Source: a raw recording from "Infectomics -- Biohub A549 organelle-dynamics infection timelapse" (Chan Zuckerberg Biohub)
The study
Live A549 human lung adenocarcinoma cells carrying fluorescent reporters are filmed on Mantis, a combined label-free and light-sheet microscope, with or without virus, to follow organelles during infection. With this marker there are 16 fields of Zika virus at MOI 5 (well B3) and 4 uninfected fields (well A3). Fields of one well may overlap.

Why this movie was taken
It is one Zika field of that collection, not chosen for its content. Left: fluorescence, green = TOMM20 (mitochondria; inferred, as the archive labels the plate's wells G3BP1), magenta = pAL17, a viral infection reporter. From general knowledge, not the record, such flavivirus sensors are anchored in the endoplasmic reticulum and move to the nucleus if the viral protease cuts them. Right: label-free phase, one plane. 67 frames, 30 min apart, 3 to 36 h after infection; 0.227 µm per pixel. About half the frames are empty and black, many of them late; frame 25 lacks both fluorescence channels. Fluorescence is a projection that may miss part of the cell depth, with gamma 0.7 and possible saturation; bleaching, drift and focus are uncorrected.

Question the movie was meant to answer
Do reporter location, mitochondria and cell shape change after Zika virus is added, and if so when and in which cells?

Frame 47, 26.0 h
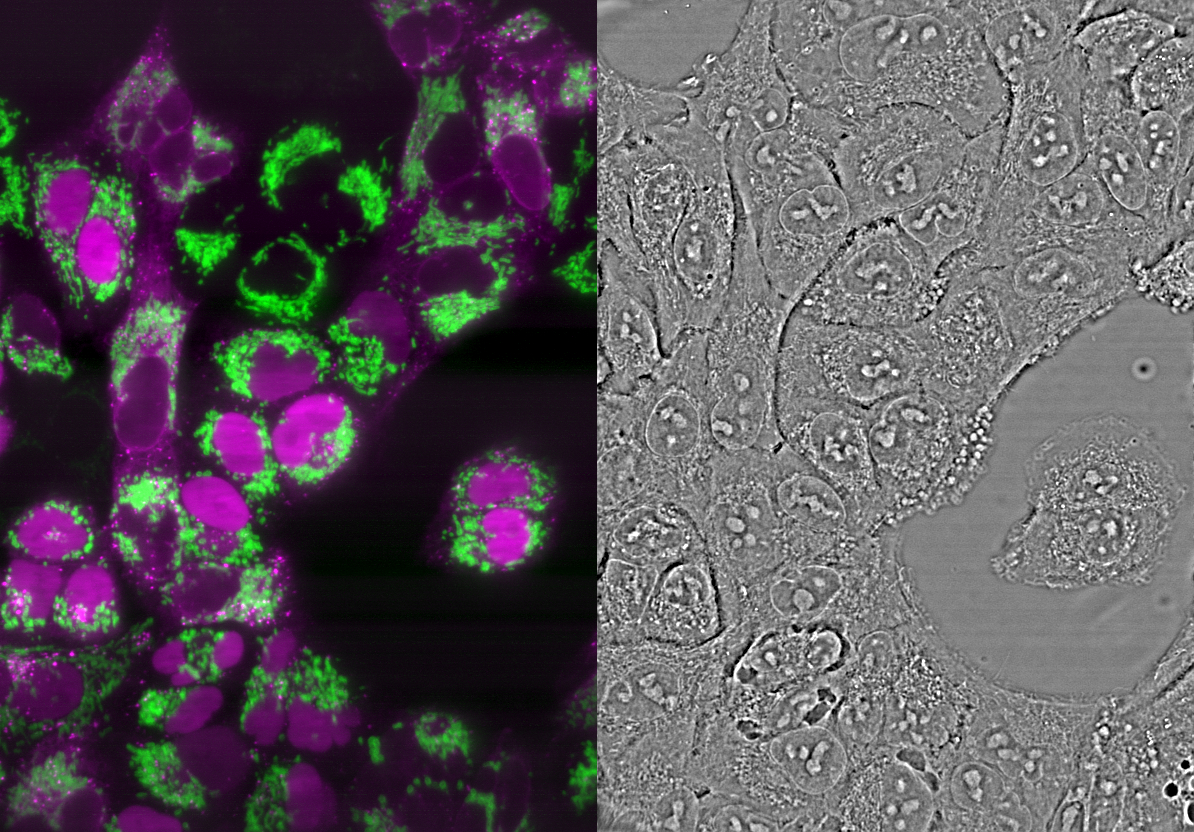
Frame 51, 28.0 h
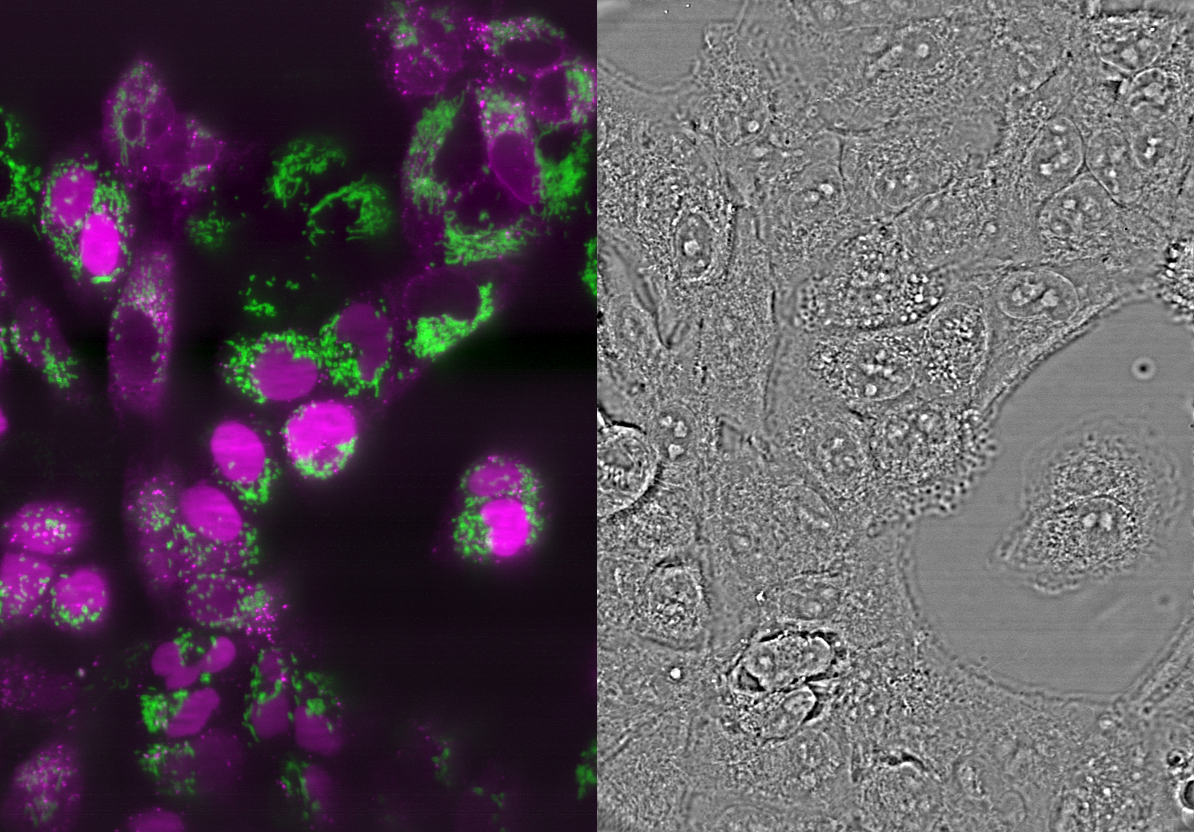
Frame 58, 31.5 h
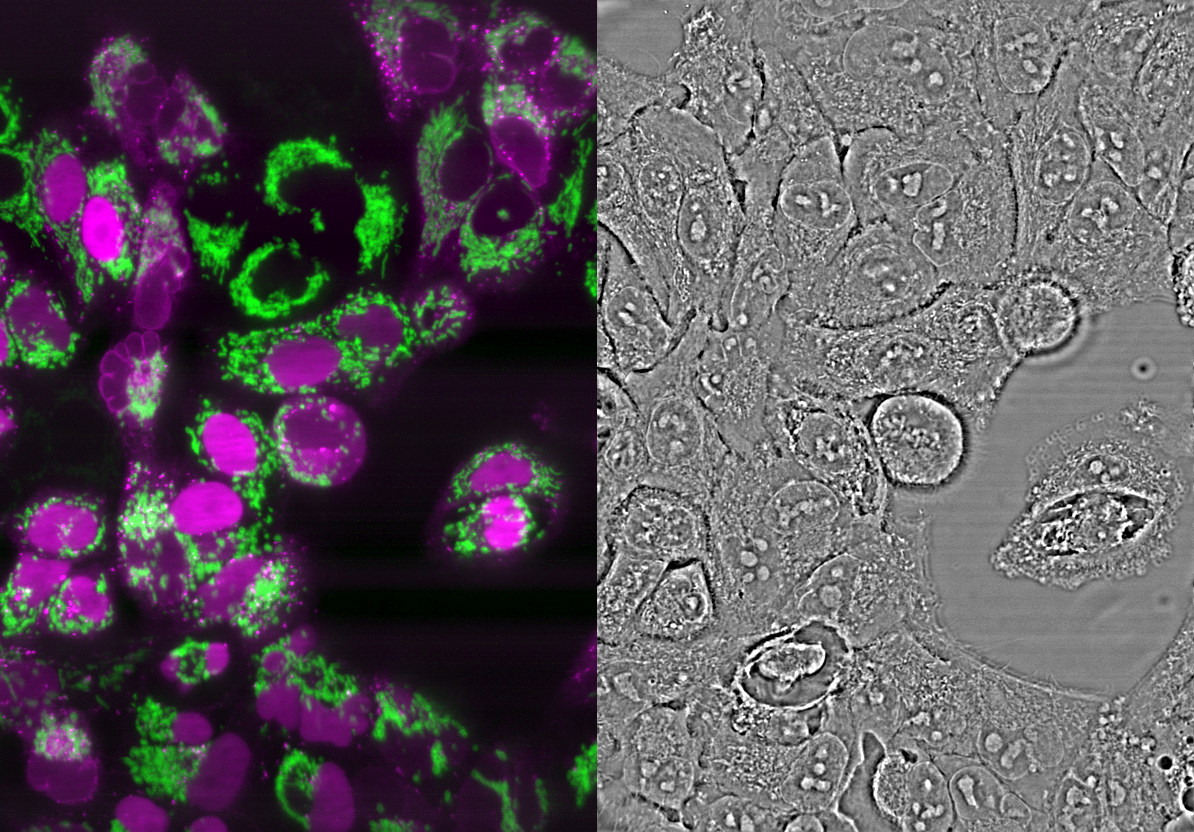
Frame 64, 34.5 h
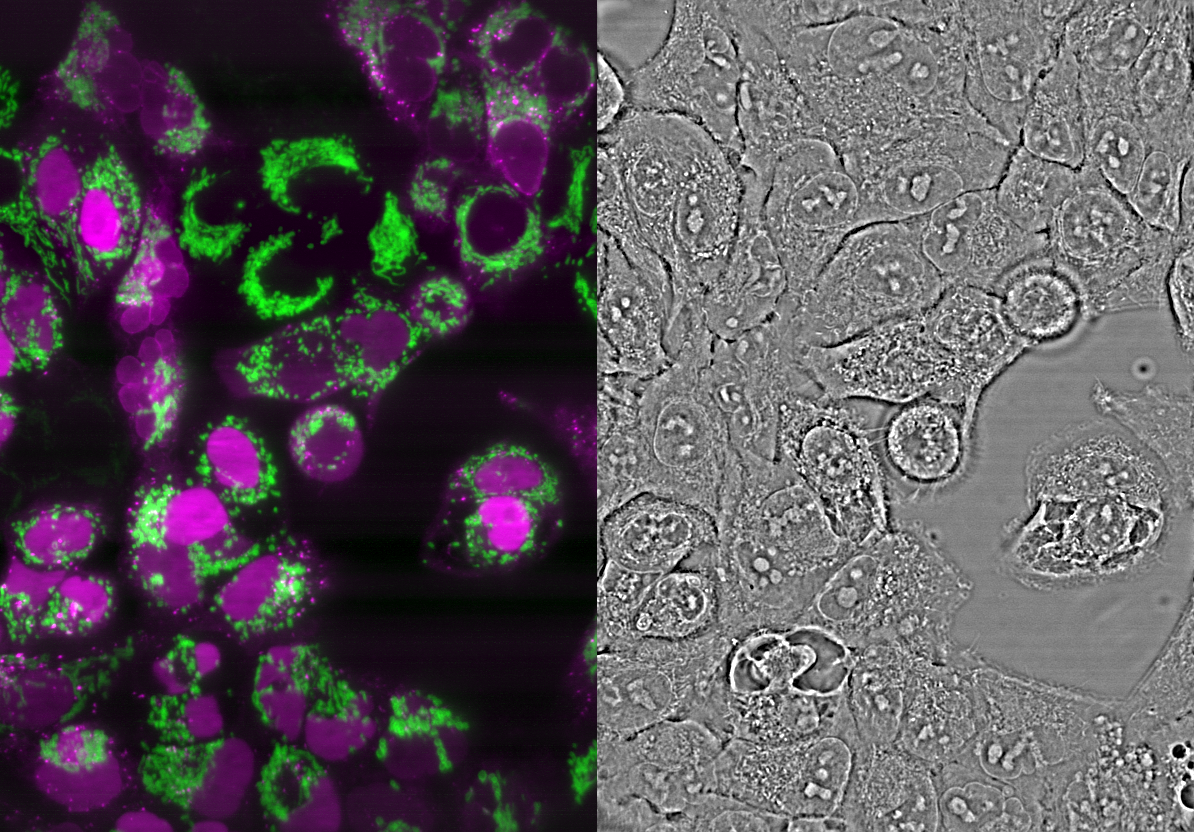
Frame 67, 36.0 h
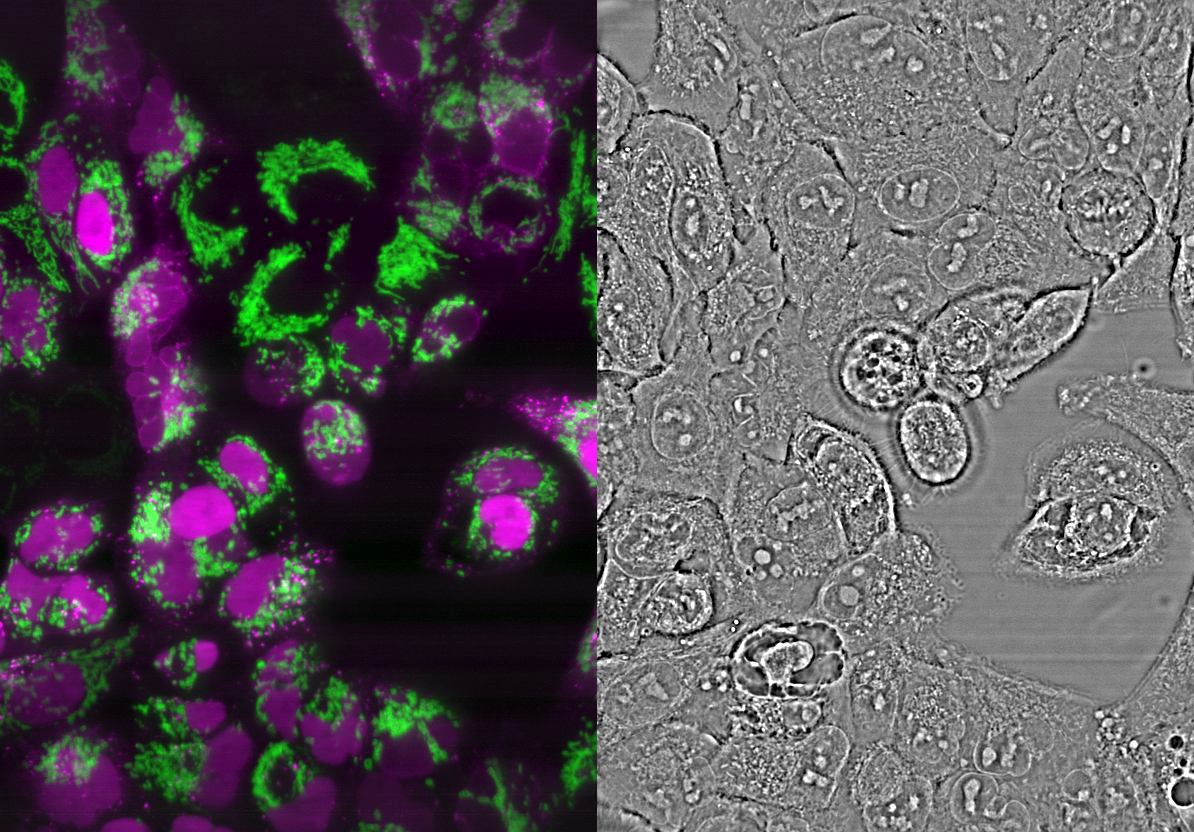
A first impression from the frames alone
One smooth nucleus yields two petal-shaped daughters, and the upper one may keep lobing after division. Seen: the mother has one smooth, rimmed oval nucleus until 28 h. Compact daughters appear at 29 h. At 31.5 h the lower daughter has a rosette of reporter-lined lobes around a TOMM20 cluster, while the upper has a mostly elongated nucleus with a small lobe. By 34.5 h the upper daughter also shows several lobes. Known: lobed nuclei can form when membrane stays tethered to chromosomes at mitotic exit. Inference: if the upper daughter really gained lobes after re-spreading, envelope reassembly alone is not enough, and interphase forces (microtubules or the centrosome-side mitochondrial mass) or excess envelope membrane may fold it. The lobes face a mitochondrial cluster, which hints at a polarised cause. Similar reporter-lined shapes occur in uninfected fields, so virus is not required.

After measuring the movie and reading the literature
Nuclei turn petal-shaped after cell division
A lung cancer cell with one smooth nucleus divided, and both daughters ended with nuclei that look like clusters of rounded petals; in some other cells the petals appeared only after the nucleus had re-formed, in others they were there as soon as it could be seen, and they also occur without virus.

The decisive tests cannot be made here: there is no chromatin, lamin or microtubule marker, no 3D, and no reporter-free comparison was scored. What can be seen is this. An elongated A549 cell has one smooth nucleus until 28 h and is two round daughters at 29 h, so its division took about an hour or less. At 31.5 h the lower daughter has about six petals round a bright reporter focus and its mitochondria, and the upper has one large lobe and two small ones. By 34.5 h the upper shows four. The observation is real, with the correction that the upper nucleus was already three-lobed at 31.5 h. Its gain of one lobe falls in a three-hour gap and could be rotation or projection. The lower daughter gained none (about 6, then 5-6, then 5).

So the focal cell does not show that lobing continues after the nucleus is rebuilt. Other cells bear on that. Of five lobed divisions whose first rimmed frames were recorded, two went from a single outline to three or more lobes: one at 22.5 to 26 h with close sampling, and one between 6 and 12.5 h with gaps. A third, uninfected, went from two lobes to a rosette. Two, one uninfected and one in a Zika field, had several compartments as soon as a rim was visible. One further nucleus, in interphase, became notched without a rounding being seen; its solidity moved from about 0.92-0.96 to about 0.82 with scatter in between. Both partition at mitotic exit and later folding probably occur. The movies are projections, so an edge-on or flattening nucleus could hide early lobes, and separate micronuclei cannot be told from joined lobes.

Virus is not required. By eye and unblinded, 6-7 of 15 divisions in three Zika fields and 1-3 of 20 in three uninfected fields gave lobed daughters, but 5-6 of the positives are in this one field and another Zika field had 0 of 6. Field or clone would explain that as well.

The record says nothing on nuclear shape and has no paper. The nearest known result is progressive, microtubule-driven deformation of newly formed nuclei after mitotic slippage, where normal diploid divisions stayed stable (PMC13672370). Lobing tied to mitotic exit is also known with progerin, YB-1 loss and TPX2 excess. What is left as new is small: delayed petal formation in two or three A549 daughters after undrugged, normally timed divisions. The cause is untested. The deciding experiment is 3D chromatin and lamin imaging every few minutes for six hours after anaphase, in reporter and reporter-free cells, with microtubules removed after envelope closure.

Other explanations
1. All lobing is set at mitotic exit and only becomes visible as the nucleus swells and flattens: about 0.3. For: 2 of 5 timed divisions; the lower focal daughter stayed at 5-6 lobes. Against: one outline before lobes in 2 of 5; the interphase nucleus. 2. Projection or rotation hides lobes that were already there: about 0.2 overall, about 0.4 for the upper focal daughter alone (three compartments already at 31.5 h; gap 31.5-34.5 h). 3. Separate micronuclei from mis-segregation: not excluded for single lobes, since complete rims lie between some; nucleoli fit either. 4. Overlapping cells: unlikely (<0.05), two phase-bright daughters are seen. 5. Zika as cause: not required; raised frequency not shown. 6. Reporter expression distorting the envelope: open, no reporter-free daughter scored. Rivals 3, 5 and 6 can act together with the others.

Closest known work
Nearest: PMC13672370 (opened, passages read): RPE-1 nuclei after mitotic slippage reform and then deform progressively in early G1; microtubule bundles lie in invaginations and nocodazole reduces them. Same: deformation grows after envelope reformation. Differs: induced tetraploid slippage cells; their diploid divisions keep stable shape. Left as new: the same order in 2-3 A549 daughters after undrugged, normally timed divisions.
PMC13327547 (opened, passages): progerin-expressing cells get pronounced lobulation only after division. Differs: mutant lamin.
PMC4350100 (opened, passages): YB-1 knockdown lobulates HeLa G1 nuclei through microtubules at telophase; low nocodazole reduces it. Differs: knockdown.
PMC7072206 (opened, passages): TPX2 excess gives doughnut nuclei round centrosomes from telophase. Differs: cause and shape.
PMC8699624 (opened, passages): Zika viroplasm makes a bean-shaped nucleus by 24 h. Differs: one concavity, no division.
PMC5180086 (opened, passages): more abnormal mitoses and micronuclei in Zika-infected neural progenitors; no petals in the passages read.
PMC8019731 (not opened, abstract): microtubules and dynein in neutrophil hypersegmentation.

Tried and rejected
Infection effect: unblinded, post hoc by-eye count of divisions with a daughter of three or more lobes. Zika 6-7 of 15 (main 5-6 of 6, the uncertain one being the frame 4 division; B_3_000001 1 of 3; B_3_003003 0 of 6), uninfected 1-3 of 20. Fisher p for tables run: 6/15 v 1/20 0.027; 7/15 v 1/20 0.011; 6/15 v 3/20 0.13. Divisions in a field are not independent and nearly all positives are in one field chosen because it showed lobing, so not claimed. Census was not exhaustive: several crops missed the dividing cell (other7 row 0; other4 row 1; other2 rows 3-6), other4 row 3 was hard to read, and other4 row 6 repeats row 5. Main divisions at frames 7, 27, 32-33 and 53 are too sparsely sampled to time lobing. The watershed over-segments cytoplasm, so counts rest on its rims plus eye. Areas of the interphase nucleus were unreliable. Frames 38 and 51 are dim or out of focus. Saturated neighbouring nuclei were not used for rims. The reporter-free comparison was not run.

